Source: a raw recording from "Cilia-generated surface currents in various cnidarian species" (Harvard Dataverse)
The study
Live cnidarians of many groups, from corals and anemones to jellyfish, were filmed after a concentrated suspension of fluorescent beads was applied, to trace any water movement along the body surface. There are usually three specimens or colonies per species; no treatments or controls are recorded.

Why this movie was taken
It is one recording of a survey across species, showing Craterolophus convolvulus specimen #1, a stalked jellyfish (staurozoan) with clusters of knobbed tentacles. Beads are 63-75 µm; when they were applied is not recorded. Colour-camera video under red fluorescence lighting, single view. Beads are bright dots, clumps or clouds, and discs when out of focus; glow enlarges them. Cilia are not labelled and no tissue stain is recorded; tints depend on lighting. The animal's orientation and the µm/pixel scale are unknown. The 343 frames are 0.1001 s apart, 0.0 to 34.2 s, if 29.97 frames/s is real time; one frame in 3 kept, shrunk 4.50x, contrast unchanged. Beads can also move by sinking, leftover flow from application or the animal's own movements, and can stick in mucus; whole-view shifts and focus or brightness changes may come from the camera or operator.

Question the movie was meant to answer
Do beads near the animal reveal any water movement along its surface, and if so, where and in which direction?

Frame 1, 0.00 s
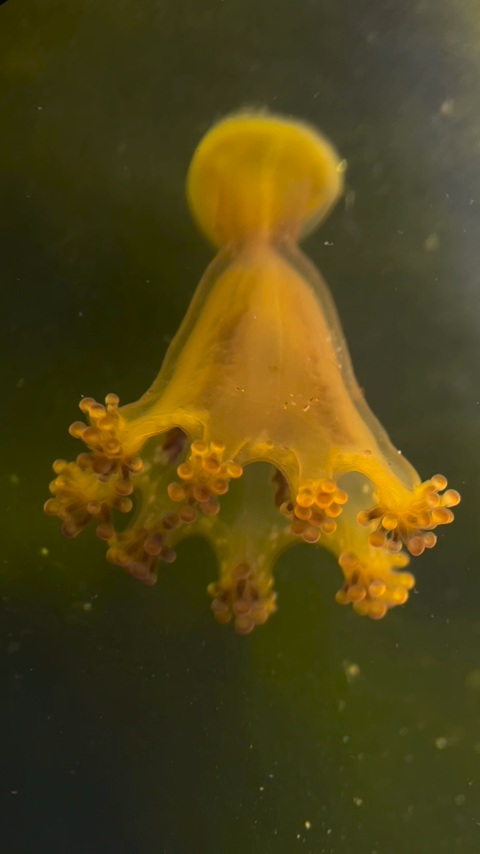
Craterolophus is a staurozoan, a jellyfish that lives attached rather than swimming. The rounded end is most likely the peduncle, whose base normally grips the substrate, joined by a narrow neck to the calyx, the flared cup that holds the gut. The cup's rim is drawn out into arms, with about eight tentacle clusters visible. Each tentacle ends in a knob that, in stalked jellyfish generally, is packed with stinging cells; arms that catch prey bend inward to pass it to the mouth inside the cup. The clear border along the calyx is probably mesoglea beneath thin epidermis, and the darker bands inside may be gonads.

The beads test whether this epithelium moves water. Beating cilia could carry beads steadily along the surface, while muscle contraction would move them in step with the body, and mucus would hold them still.

The animal is now relaxed and feeding-ready in posture: the calyx is open, the arms are spread with rounded bays between them, and the tentacles are extended, so nothing suggests a defensive contraction. A few bright grains lie on or in front of the lower calyx wall, perhaps stuck beads, and scattered particles hang in the water beyond the arms. One frame cannot show whether any are moving.

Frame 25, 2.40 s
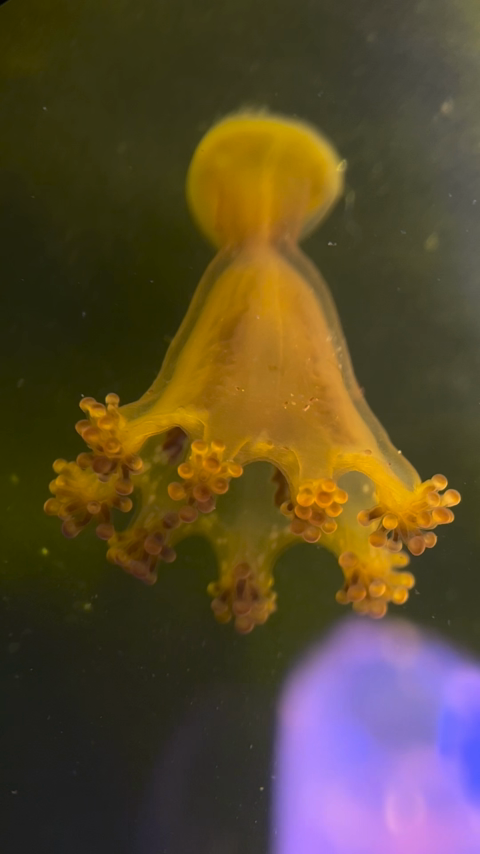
The animal holds its open, relaxed posture: the arms, tentacle knobs and calyx margin keep the same positions for 2.4 s, so neither muscle contraction nor prey-handling is visible. The grains on the lower calyx also keep their places relative to the wall, which supports their being stuck, probably in mucus, or being embedded spots, rather than beads carried by cilia.

Most particles beyond the arms hardly move either. Free 63-75 µm beads in a current would be expected to shift, so the water there is nearly still or these specks are on the tank wall; they say little about flow at the epidermis.

At the end, a large, blurred object appears beyond the lower arms, probably the operator's pipette nearer the camera, perhaps about to deliver beads. The tentacles have not withdrawn, but it has only just appeared, so a response cannot yet be judged. Bead movement after this could be caused by the operator.

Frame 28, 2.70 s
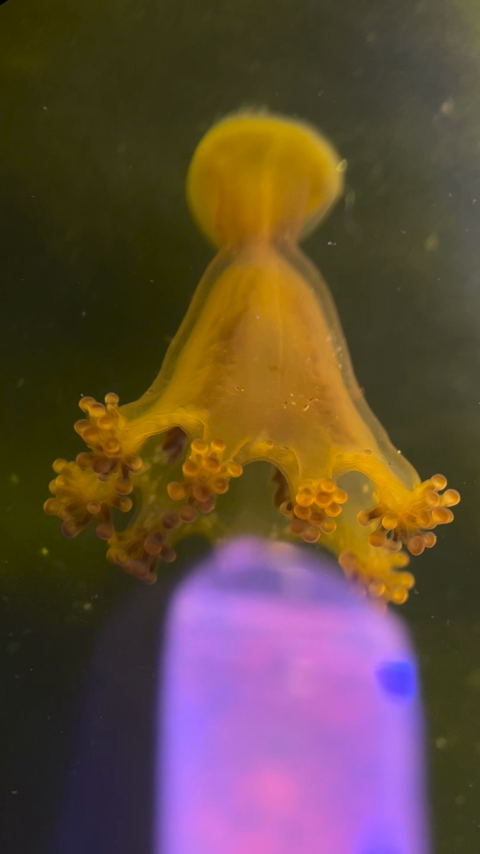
The stalked jellyfish does not react as the pipette sweeps across the view of its lower arms. The cluster it covers and then partly uncovers keeps its knobs extended in the same arrangement, and the calyx, neck and visible arms hold their shape. Cnidarian tentacles and arms commonly shorten by muscle contraction when touched or jolted, so the animal has probably received no strong mechanical stimulus. However, 0.3 s is short for a response, and the lowest central cluster is now hidden.

The grains on the lower calyx also stay put, and particles still in view beside the animal are not swept along. A pipette moving this fast through the water should stir them, so it is more likely still above the water surface, with the dark double beside it perhaps its reflection or shadow. A line across its translucent tip looks like the edge of the liquid it holds, probably the bead suspension, but no bead cloud appears yet. This interval gives no evidence for or against ciliary flow.

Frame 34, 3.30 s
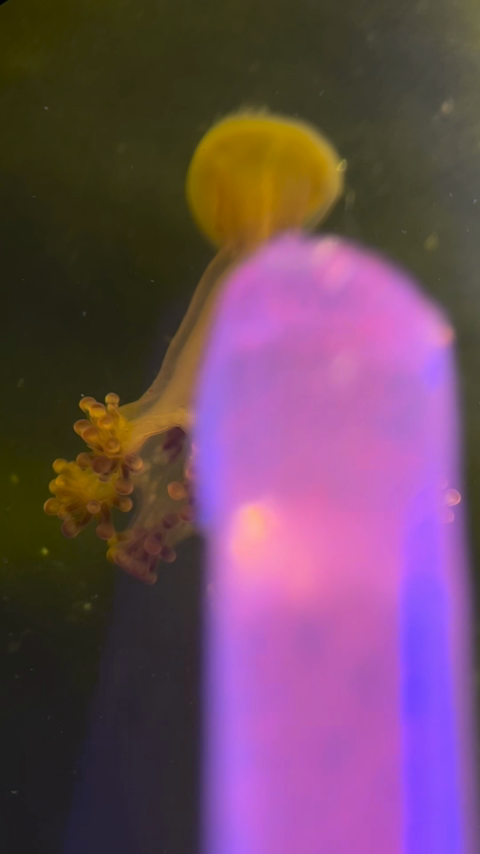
The stalked jellyfish still gives no contraction as the pipette advances across its calyx almost to the neck. The peduncle keeps its outline, and the uncovered arm clusters keep their knobs spread. A lower cluster that was largely hidden comes briefly back into view at 3.10 s in the same place and shape. By 3.30 s the animal has had about 0.6 s more to respond, so the pipette has probably not touched it. The arms beside the pipette darken, most likely because it blocks their light; that is not a tissue change, and this brief shading triggers no visible withdrawal.

Particles beside the peduncle and outer arms also hold their positions. A tube pushed through the water this close should displace them, unless they are on the wall, so it is probably still above the water. The calyx wall and its grains are now mostly covered, leaving ciliary flow there untestable for the moment.

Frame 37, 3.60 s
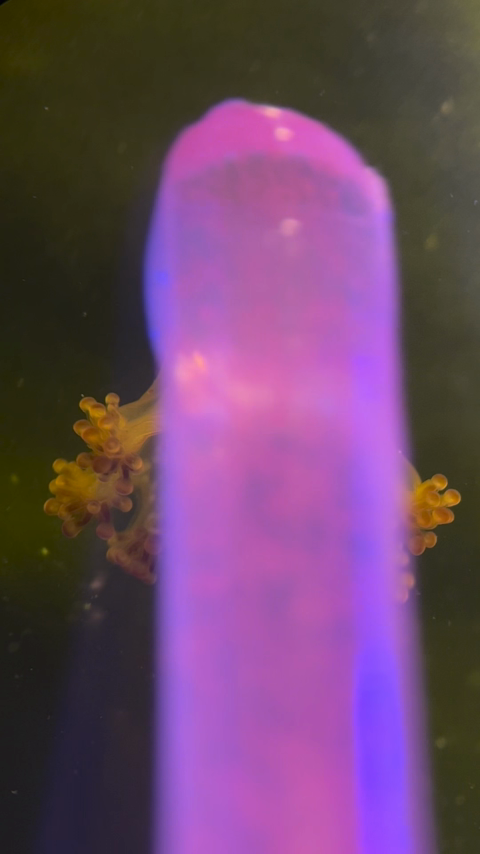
The stalked jellyfish stays relaxed while the pipette travels the length of its body to cover the peduncle. As it shifts sideways, two inner arm clusters show again at 3.40 s, and by 3.60 s a cluster on the opposite side emerges, its knobs still spread and its outermost ones where they were at 3.30 s. The peduncle keeps its outline until it is hidden. Muscle contraction would pull arms and knobs toward the calyx, so these uncovered clusters strengthen the case that the animal has not been touched; a response in the hidden calyx or peduncle cannot be excluded.

Particles beside the animal stay in place, again with no sign of stirred water. Faint specks within the dark double do shift, but they move along with the pipette and are probably highlights in its reflection, not beads carried by flow. With the calyx wall covered, these frames cannot test for ciliary transport there.

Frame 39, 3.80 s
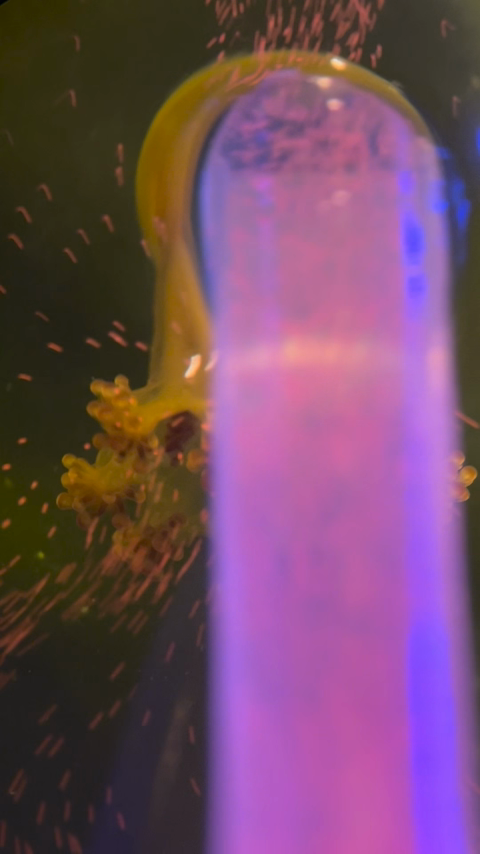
The operator has now delivered the beads, so the water moves because of the application, not because of the stalked jellyfish's cilia. By 3.70 s, beads radiate in long streaks in all directions around the pipette; by 3.80 s the streaks are shorter, some are hooked, and denser groups lie beyond the peduncle and lower arms. A burst that starts and slows within 0.2 s fits a pipette tip touching the surface and releasing its suspension, perhaps with a surface-tension film driving beads across the water. Cilia would be expected to give slower, sustained transport that follows the epidermis.

The peduncle, rounded before it was covered, suddenly looks like a broad arch wrapped around the tip, and the visible arms and knobs are slightly displaced, while a background speck stays nearly put. Water drawn up around the pipette bends light and would stretch the image in this way, so this is probably not a change in the tissue. The arms still visible keep their knobs spread outside the rim, and none has folded inward, so there is no muscle response in the first 0.1 s after the beads arrive.

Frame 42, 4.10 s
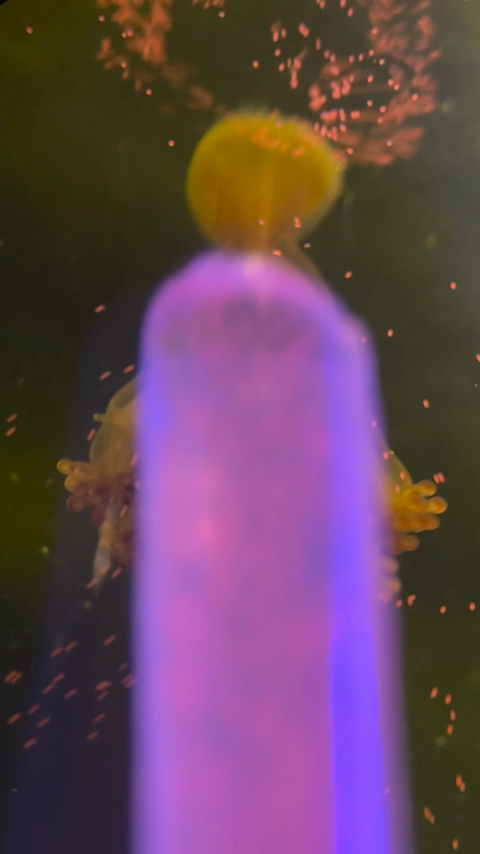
The stalked jellyfish contracts, about 0.3 s after the first beads arrive. At 3.90 s the uppermost arm on one flank still spreads its knobs outside the calyx rim; by 4.00 s that cluster has swung in beneath the rim, leaving one small stub outside, and by 4.10 s the margin there bulges as a smooth rounded fold with its neighbour's knobs drawn closer. So fast an inward fold is muscle. Craterolophus has a ring muscle divided into eight sections between the arms, and each longitudinal muscle band runs to one arm and its tentacle stems (PMC5088631), so one flank can fold alone. The outer arm of the opposite flank, glimpsed at 4.10 s, is still extended. Contact with beads or the jolt of the water are likely triggers.

The peduncle changes differently: a broad arch at 3.80 s, it is again a compact bulb by 4.10 s, as expected if the bent water surface relaxes when the pipette moves off. Craterolophus lacks the longitudinal peduncle muscles of many stalked jellyfish (PMC5088631), so this is probably optical.

Most bead streaks shorten almost to dots while a dense group gathers beyond the peduncle; this follows the pipette and cannot be assigned to cilia.

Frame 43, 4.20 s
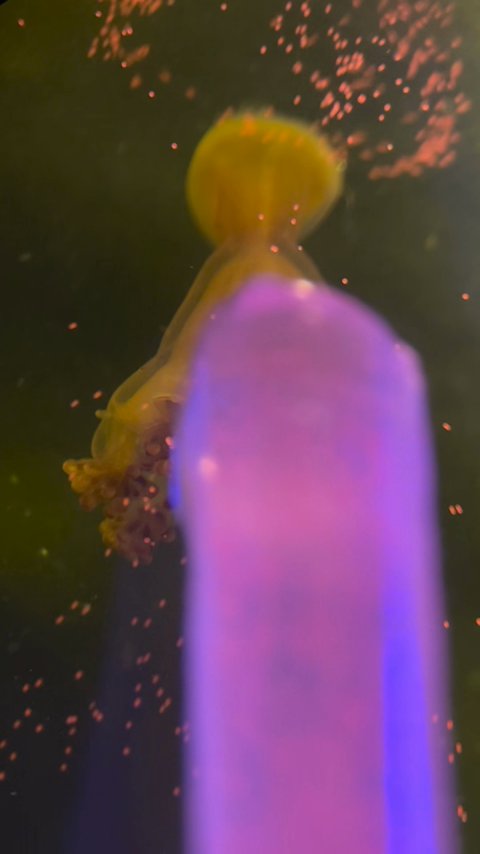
The stalked jellyfish's uncovered flank is contracted. The calyx margin bulges outward as a smooth fold, the uppermost arm is tucked beneath it with only a stub showing, and the knobs of the next two arms are bunched against the rim, well inside their earlier reach. The peduncle keeps the rounded shape it had at 4.10 s, and the calyx border is crisp, so rippled water does not explain the folded arms. Coronal muscle narrowing this stretch of rim and longitudinal muscle shortening its arms and tentacles would together tuck the stinging knobs away. In stauromedusae such contraction greatly reduces the animal's volume (PMC5088631), so a protective response is likely. The opposite arms are hidden again.

The dense bead group beyond the peduncle loosens and spreads away from the animal, while beads over the neck shift only slightly. Beads beside the calyx seem to move outward on both sides. This divergence, in beads probably still at the water surface, fits the fading push from application, not ciliary transport. Some beads overlie the exposed knobs, but whether they touch mucus or float above cannot be told yet.

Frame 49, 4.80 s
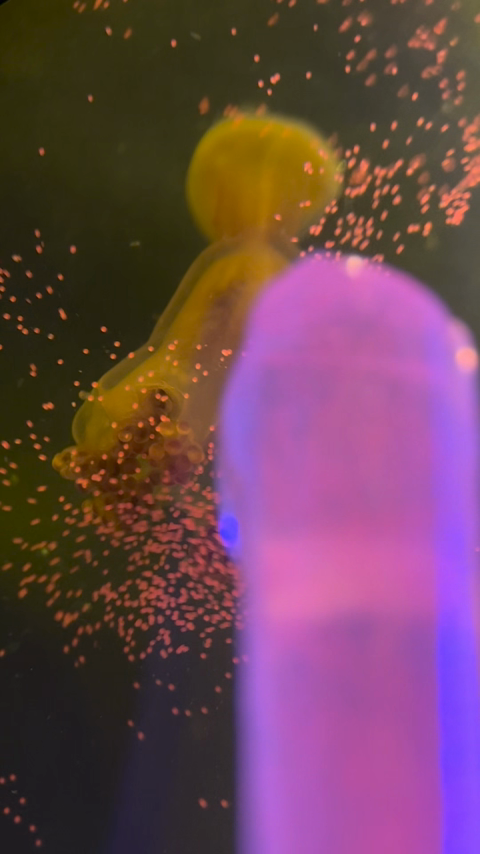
The stalked jellyfish keeps one flank contracted as a second bead delivery reaches it. From 4.20 to 4.40 s the outermost knobs draw in a little further, and while the water is calm and the image sharp, the arms stay bunched under the bulging rim. That persistence confirms a muscular contraction, not a distortion by ripples. The peduncle and neck keep their shape, in line with the lack of longitudinal muscle in the stalk of this genus.

Until 4.50 s the earlier beads drift slowly as dots. At 4.60 s new beads appear as long streaks fanning out beside the neck, past the calyx and over the folded arms, then shorten to near dots by 4.80 s. So sudden a start, in many directions at once, fits another release from the pipette at the water surface. Cilia would not switch on and fade like this, although slow ciliary transport could be hidden beneath it. The flank neither reopens nor clearly tightens further after this pulse. Dense beads now overlie the tentacles, where mucus could catch them, but none is clearly stuck.

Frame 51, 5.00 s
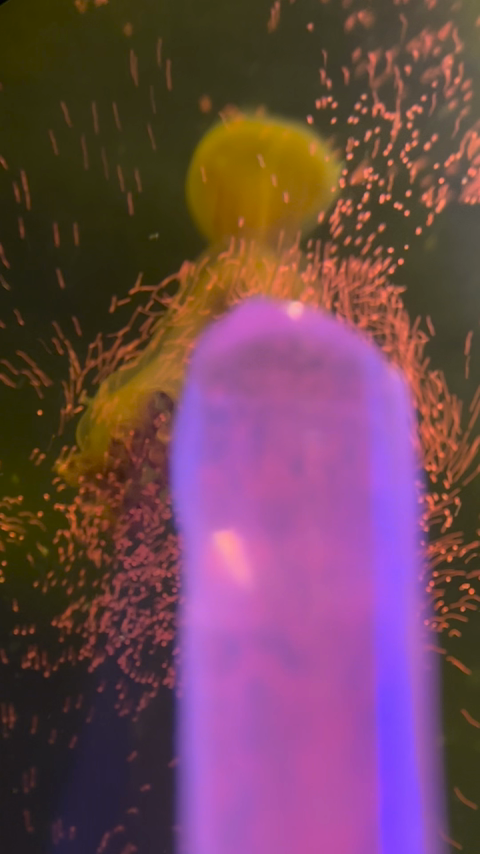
The stalked jellyfish, still contracted on its visible flank, now sits beneath a third imposed disturbance, so the bead motion again reports the operator's pipette rather than ciliary transport. At 4.90 s the beads are almost dots, with the last push nearly spent; by 5.00 s they are streaks fanning around the pipette tip, over the neck and calyx and well beyond the animal. Many streaks cross the body outline instead of following the epidermis, which supports these beads being at or near the water surface, above the tissue.

The calyx border and neck are sharp at 4.90 s but smeared at 5.00 s, while the peduncle farther from the pipette keeps its shape. Such local blurring fits a rippled surface and overlying beads; it is separate from the real contraction, which was already present while the view was clear.

The bulging rim and the tucked arm are plain at 4.90 s, and the outermost knobs stay beside the rim at 5.00 s, so this pulse brings no clear further shortening. The covered arms cannot be judged.

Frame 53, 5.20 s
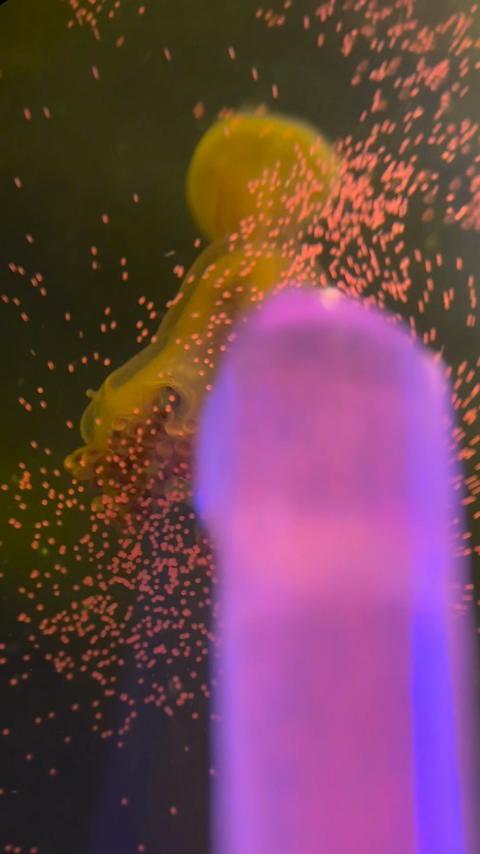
The stalked jellyfish's calyx regains a crisp outline as the third push fades, so the extra smearing at 5.00 s was optical, and what remains is the contraction itself. On the visible flank the rim still bulges over its folded arms, with the outermost knobs almost where they were at 5.00 s; nothing has re-extended. About a second after it began, the muscle on this side is therefore still holding the arms in, while the peduncle has kept its shape throughout.

Bead streaks shrink to near dots beyond the arms within 0.2 s, while beads beside the peduncle still leave short streaks. The dense band that lay at the neck spreads across one side of the peduncle, crossing its outline without turning along the epidermis. This fits beads carried at or near the water surface by leftover flow from the pipette. Beads overlie the knobs, but none can yet be called captured in mucus, and ciliary transport remains untestable.

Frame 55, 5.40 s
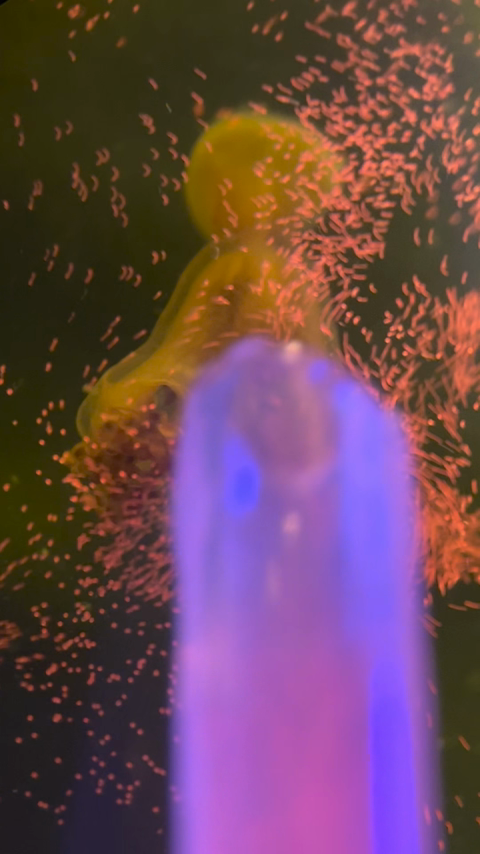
The stalked jellyfish is hit by a fourth imposed disturbance while still contracted, before its own surface currents could be tested. By 5.30 s the beads near the calyx and arms are almost dots, so the previous push had nearly died away. By 5.40 s they are streaks again, and a dense new patch of beads lies beside the pipette, beyond the hidden arms. The pipette tip looks clearer than before, so it has probably expelled most of its suspension.

Many streaks are hooked, including those in open water well away from the peduncle. A bead that turns within one exposure is probably riding a passing ripple, whereas cilia would carry beads smoothly and close to the epidermis.

The visible flank neither relaxes nor tightens further: its rim stays folded with the outermost knobs beside it, and the peduncle and neck keep their form. The opposite flank, last seen extended at 4.10 s, is still hidden. Bead capture in mucus cannot be judged either.

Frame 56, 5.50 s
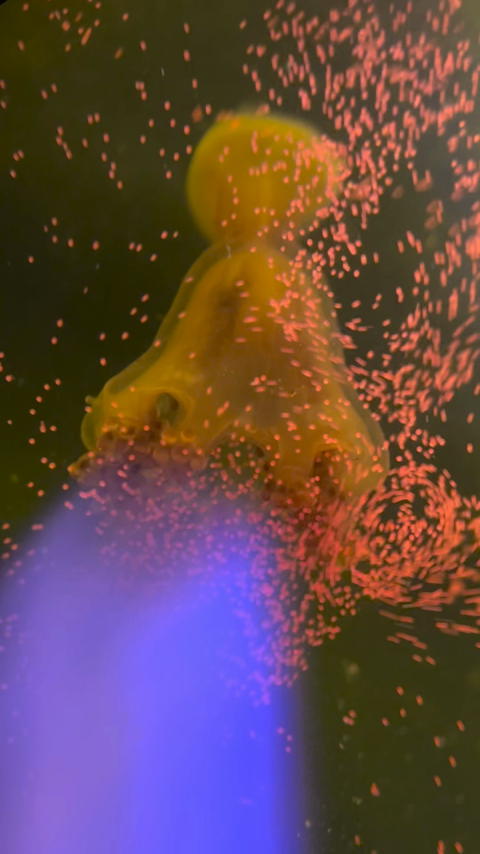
The stalked jellyfish is now contracted on both flanks. As the pipette slides off, the long-hidden side reappears with its margin bulging over a dark, drawn-in cluster, although its outer arm was still extended at 4.10 s; it must have folded while covered. The first flank remains folded as well. The calyx still runs smoothly from neck to rim, so this is not a collapse of the whole cup. The rim narrows and the arms tuck under it, as expected from coronal muscle between the arms and longitudinal muscle within them. The delay between flanks suggests that sectors respond separately, perhaps each to the water or beads reaching it.

Beads just beyond the newly exposed arms trace an eddy, with curved streaks circling a centre in open water. It appears within 0.1 s beside the pipette's former position, so the departing pipette probably spun it up. Cilia would more likely drive slower flow along the epidermis. Streaks over the peduncle and neck have meanwhile shortened, many nearly to dots, so the push is fading there. Ciliary transport still cannot be separated from this stirring.

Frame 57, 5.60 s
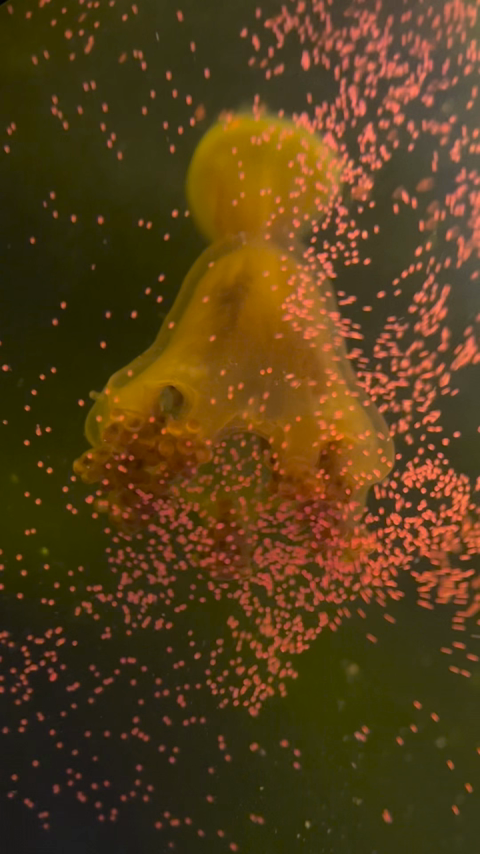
The stalked jellyfish is fully exposed as the pipette leaves, and it is partly closed. Compared with its starting posture, the outer arms of both flanks are folded beneath bulging stretches of rim and their knobs are tightly bunched. The contraction is incomplete: an open bay remains between the arms, and at least the lowest central cluster, veiled by beads, still hangs below the rim. Arms therefore differ in how far they have withdrawn, in keeping with muscles arranged arm by arm and not as one sheet.

Beads lie as near dots where the pipette had just been, so most of it was probably above the water with only its tip touching. The eddy beside the arms has lost its clear circling pattern, leaving short streaks, as expected of stirred water slowing without a driving force. Beads gather over the tentacles, but capture in mucus is not established. Leftover flow still masks any ciliary transport; beads that keep moving along the epidermis once it fades would be more informative.

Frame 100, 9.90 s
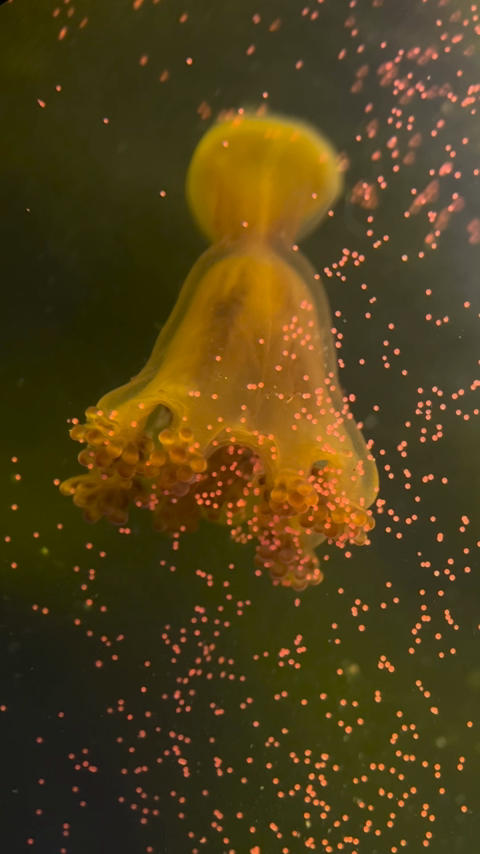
The stalked jellyfish eases its first contraction, then contracts a second time and reopens. From 5.7 to 6.7 s the knobs of one flank spread outward again, and two low clusters hang below the rim. At 6.9 s one lower arm on that flank and the lowest central arm blur with speed, and by 7.0 s they have been pulled in, filling the bay with dark tissue. The last low arm snaps in at 7.1 s, sweeping nearby beads into streaks. By 7.3 s all visible arms are tucked up and the rim is narrower, while the peduncle barely changes. Each arm folds within about 0.2 s. The low clusters start to slide out again by about 8 s, and by 9.9 s knobs on both flanks have spread, although the bay stays filled.

Longitudinal muscle pulling in separate arms, with coronal muscle narrowing the rim, explains this. The second contraction comes about 1.5 s after the last push, so bead contact or spontaneous activity, which is irregular in other stalked jellyfish (PMC5088631), are both possible. The mouth is hidden, so whether any bead reached it is unknown.

Beads thin out around the arms. Some remain over one calyx flank, perhaps in mucus. No steady path along the epidermis points to cilia.

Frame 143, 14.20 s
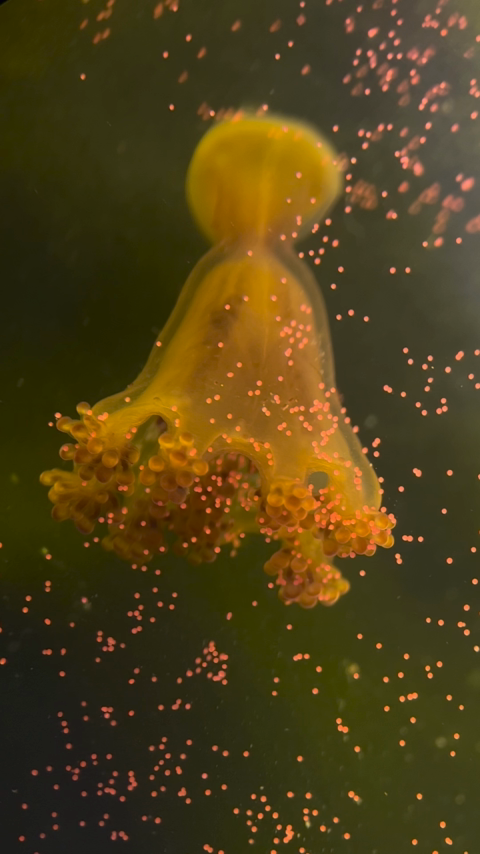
The stalked jellyfish keeps relaxing, reversing most of its earlier contraction over about four seconds. Knobs on both flanks spread outward, the lowest cluster lengthens and loosens away from the rim, and gaps between the arms widen. The peduncle barely changes. Relaxing muscle, with elastic recoil of the mesoglea, would restore the feeding posture this way. No arm bends toward the mouth, so the beads do not visibly elicit feeding.

Beads beyond the arms drift away and sideways together, slowing toward the end, while those beside the neck creep toward the peduncle. This divergence extends well into open water and fits leftover flow or a spreading surface film better than cilia, although slow ciliary flow could be hidden.

A bead group over one calyx flank keeps its place and spacing, which supports adhesion, probably in mucus, though locally still water is possible. Many beads over the lowest knobs are gone, so most there were probably drifting above rather than captured.

